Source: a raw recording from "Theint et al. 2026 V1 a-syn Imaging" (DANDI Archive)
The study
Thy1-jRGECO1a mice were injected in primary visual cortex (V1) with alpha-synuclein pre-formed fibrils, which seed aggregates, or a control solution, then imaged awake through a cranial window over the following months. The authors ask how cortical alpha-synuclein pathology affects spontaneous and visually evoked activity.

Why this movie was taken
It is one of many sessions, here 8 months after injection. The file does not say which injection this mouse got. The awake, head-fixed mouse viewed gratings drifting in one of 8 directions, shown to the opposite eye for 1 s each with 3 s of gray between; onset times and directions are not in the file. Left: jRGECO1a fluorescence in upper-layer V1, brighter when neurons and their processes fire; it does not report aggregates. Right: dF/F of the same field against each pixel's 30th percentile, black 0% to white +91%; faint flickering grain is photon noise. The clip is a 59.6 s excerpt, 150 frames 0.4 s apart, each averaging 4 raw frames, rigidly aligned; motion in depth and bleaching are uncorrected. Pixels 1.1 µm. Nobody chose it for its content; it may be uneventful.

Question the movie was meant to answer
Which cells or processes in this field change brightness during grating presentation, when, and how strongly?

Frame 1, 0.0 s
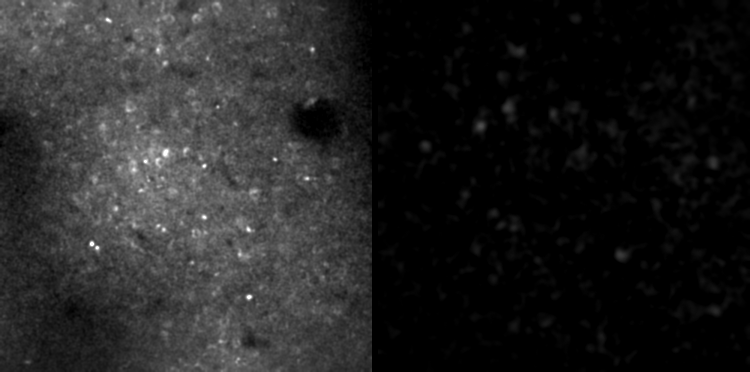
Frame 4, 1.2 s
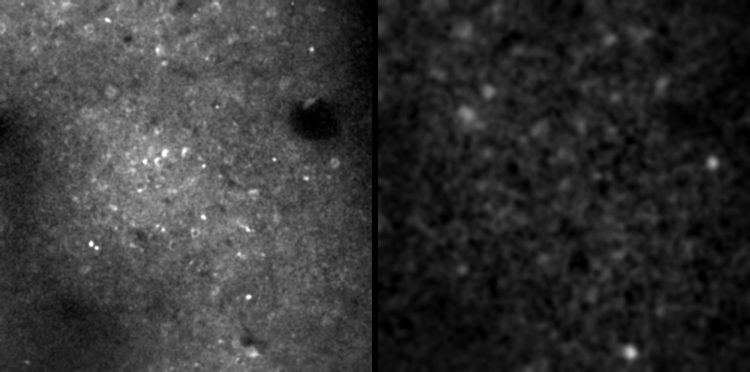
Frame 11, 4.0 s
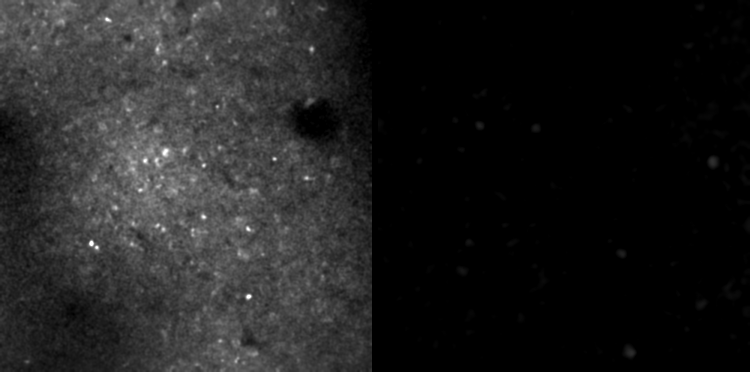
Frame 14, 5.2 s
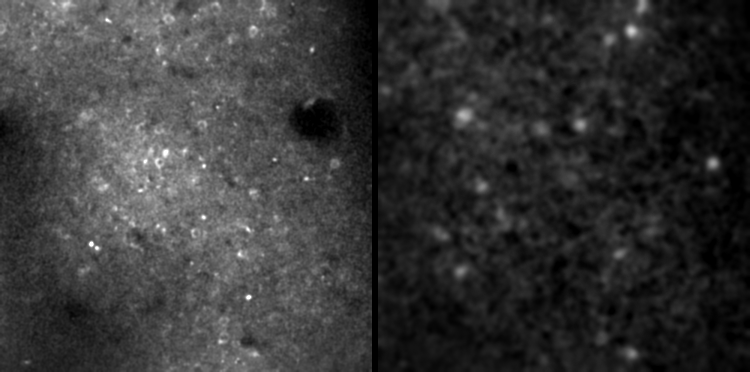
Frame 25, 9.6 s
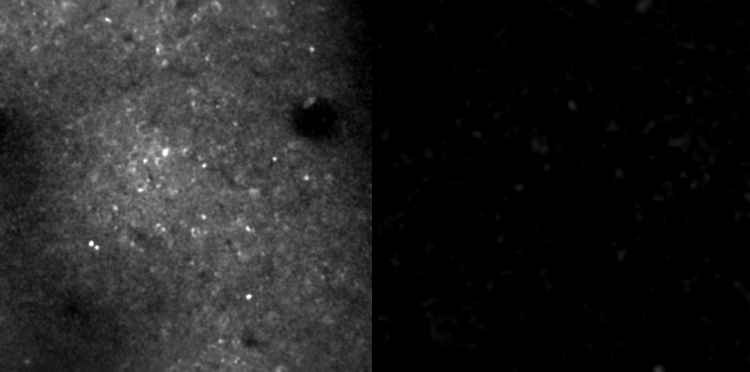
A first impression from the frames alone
Much of the activity seems to repeat after about 32 s, the length of one full set of 8 directions at 4 s each. Seen: several distinctive events recur 32 s later or close to it. The thin-process neuron switches on near 12.4 and again near 44.4 s. A right-hand soma is active at 13.6 and 45.6 s, and again at 18.4 and about 50.8 s. A lower-field soma is active at 20.0-20.4 and 52.4 s. The left-of-centre neuron tops the scale, with a process lit, at 23.2-23.6 and 55.2 s. Broad neuropil peaks fall at 26.8 and 58.8 s, and silences at 0-0.8/32.0, 4.0/36.0 and 25.2/57.2 s. Background: 8 directions x (1 s + 3 s) = 32 s. Inference: if directions come in a fixed order, this is a direction-tuned sequence. If they also step through neighbouring angles, a broadly tuned cell would be driven by 2-3 successive gratings, so the roughly 10 s 'prolonged' states could be partly visual. That would weaken the notes' argument that outlasting one cycle excludes visual drive. Against it: the 11.2 s cluster has no equal at 43.2 s, the upper-left cell peaks at 20 s but at 46.8 s in the second epoch, and less than two full periods are visible.

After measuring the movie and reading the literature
Brain cell activity repeats every 32 seconds
In this mouse's visual cortex the pattern of active cells tends to recur after 32 seconds, the time needed to show eight moving-stripe patterns once, which suggests that the patterns were shown in the same order each time.

The deciding evidence, a log of directions, is missing, as are behaviour and the full session, and the clip holds under two cycles. Within that limit, the first reader's suspicion from stills is right: activity tends to repeat after 32 s, one pass through eight directions at 4 s each.

After local background is removed, mean self-similarity of 150 regions peaks at 32.0 s. It survives permutation of trial order (p=1e-4), loss of the 100 most variable regions, and removal of shared brightness and mean activity. It is cell-specific: 116 of 150 regions resemble themselves 32 s later more than they resemble the median other region, against 73 of 150 before a black screen. Frames are not duplicated. The effect is modest: 11 of 150 regions exceed r=0.5. Of seven named cells, only the thin-process neuron (r=0.92) and one right soma (0.66) have their own best lag at 32.0 s; the 11.2 s cluster has no partner.

The same mouse at 1 month and a second mouse at 6 months repeat it; mouse 123 does not establish it in either movie; the black-screen movie lacks it. So 3 of 5 grating movies, from 2 of 3 mice, support a fixed looped order driving ordinary direction-dependent responses. This is inference. Against it stand a non-significant plain 4-s modulation in the main movie, and a narrow margin for mouse 328, where every 4-s multiple is raised.

Whether the loop steps through neighbouring angles is open. In the main movie similarity falls smoothly with distance in the sequence, but the expected response to the opposite direction, 16 s later, is absent; at 1 month the reverse holds, and mouse 328 favours 12 s.

The thin-process neuron's roughly 10-s state comes at the same place in both cycles, so outlasting one 4-s trial is no argument against visual drive. That successive gratings each drive it is not shown: its plateau has no clear 4-s modulation, its fine structure does not repeat, and its soma saturates in 30% of frames.

The preprint could not be opened; the record gives timing, not order. Showing gratings in order on a loop is documented in awake mouse V1 (PMC8397766). What remains is a caution about method: in these sessions direction may be confounded with sequence position and carry-over. The biology is expected.

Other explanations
1. Chance recurrence of slow spontaneous states: about 3%. Against: high-pass, permutation, 2 mice, black screen negative. With under two periods, any single neuron could still be chance.
2. Randomised order with coincidental alignment: about 4% for the three clear sessions; it could hold for mouse 123.
3. Arousal or locomotion locked to the loop as the main cause: about 2%. Against: the peak survives removal of global and mean ROI activity, and a cell resembles itself (0.127) but not other cells (0.000) at 32 s. A contribution to field brightness is open.
4. Light leak, depth motion, laser change: about 1% as cause, by the same test. The vessel cannot test leak (display floor).
5. Repeated frames: excluded (fine-noise r 0.02 at 32 s, 0.04 adjacent).
6. Processing: 4-frame averaging sets only the 0.4-s grid; alignment has no 32-s term; the shown dF/F baseline was not used. All six movies had the same processing and the black-screen one has no peak. The excerpt leaves 27.6 s of overlap at this lag, so further cycles are untested.

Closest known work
Nearest opened: PMC8397766 (Marks and Goard 2021; passages read): awake mouse V1, GCaMP6s, 12 grating directions 'presented in order', 2 s with 4 s gray, 8 repeats; stable responses. Same: looped ordered gratings with recurrent V1 responses. Differs: indicator, timing, 12 directions, order known, no fibril injections. Left as new: only that this dataset's sessions appear to have a fixed order, a point about method.
PMC6181368 (Thy1-jRGECO1a; passages read): tuned V1 responses to 8 directions, anaesthetised.
PMC8643497 (alpha-synuclein seeding, cortical imaging; abstract, and a search of its text for gratings gave no match): disease context only.
PMC5519560 (not opened; abstract): V1 neuropil reliably modulated by gratings.

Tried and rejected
Light leak via the vessel: uninformative. Static bright puncta as a focus check: mixed correlations with global brightness (-0.76 to 0.14), the brightest probably saturated, so not used. First trial-matrix permutation without drift removal: main p=0.0052, 285 at 1 month 0.0002, 328 0.31, mouse 123 and black 0.97-0.98; superseded by the high-passed, PSTH-removed test. Common stimulus phase across sessions from raw frame numbers: did not line up convincingly. Best-lag histogram (39 of 150 ROIs in 31.2-32.8 s, about 8.5 expected if uniform): ROIs not independent, no p value taken. Process of the thin-process neuron: best lag 30.4 s, r32 0.72. Cannot be run here: full-session lags, direction log, behaviour, same-age black-screen control.

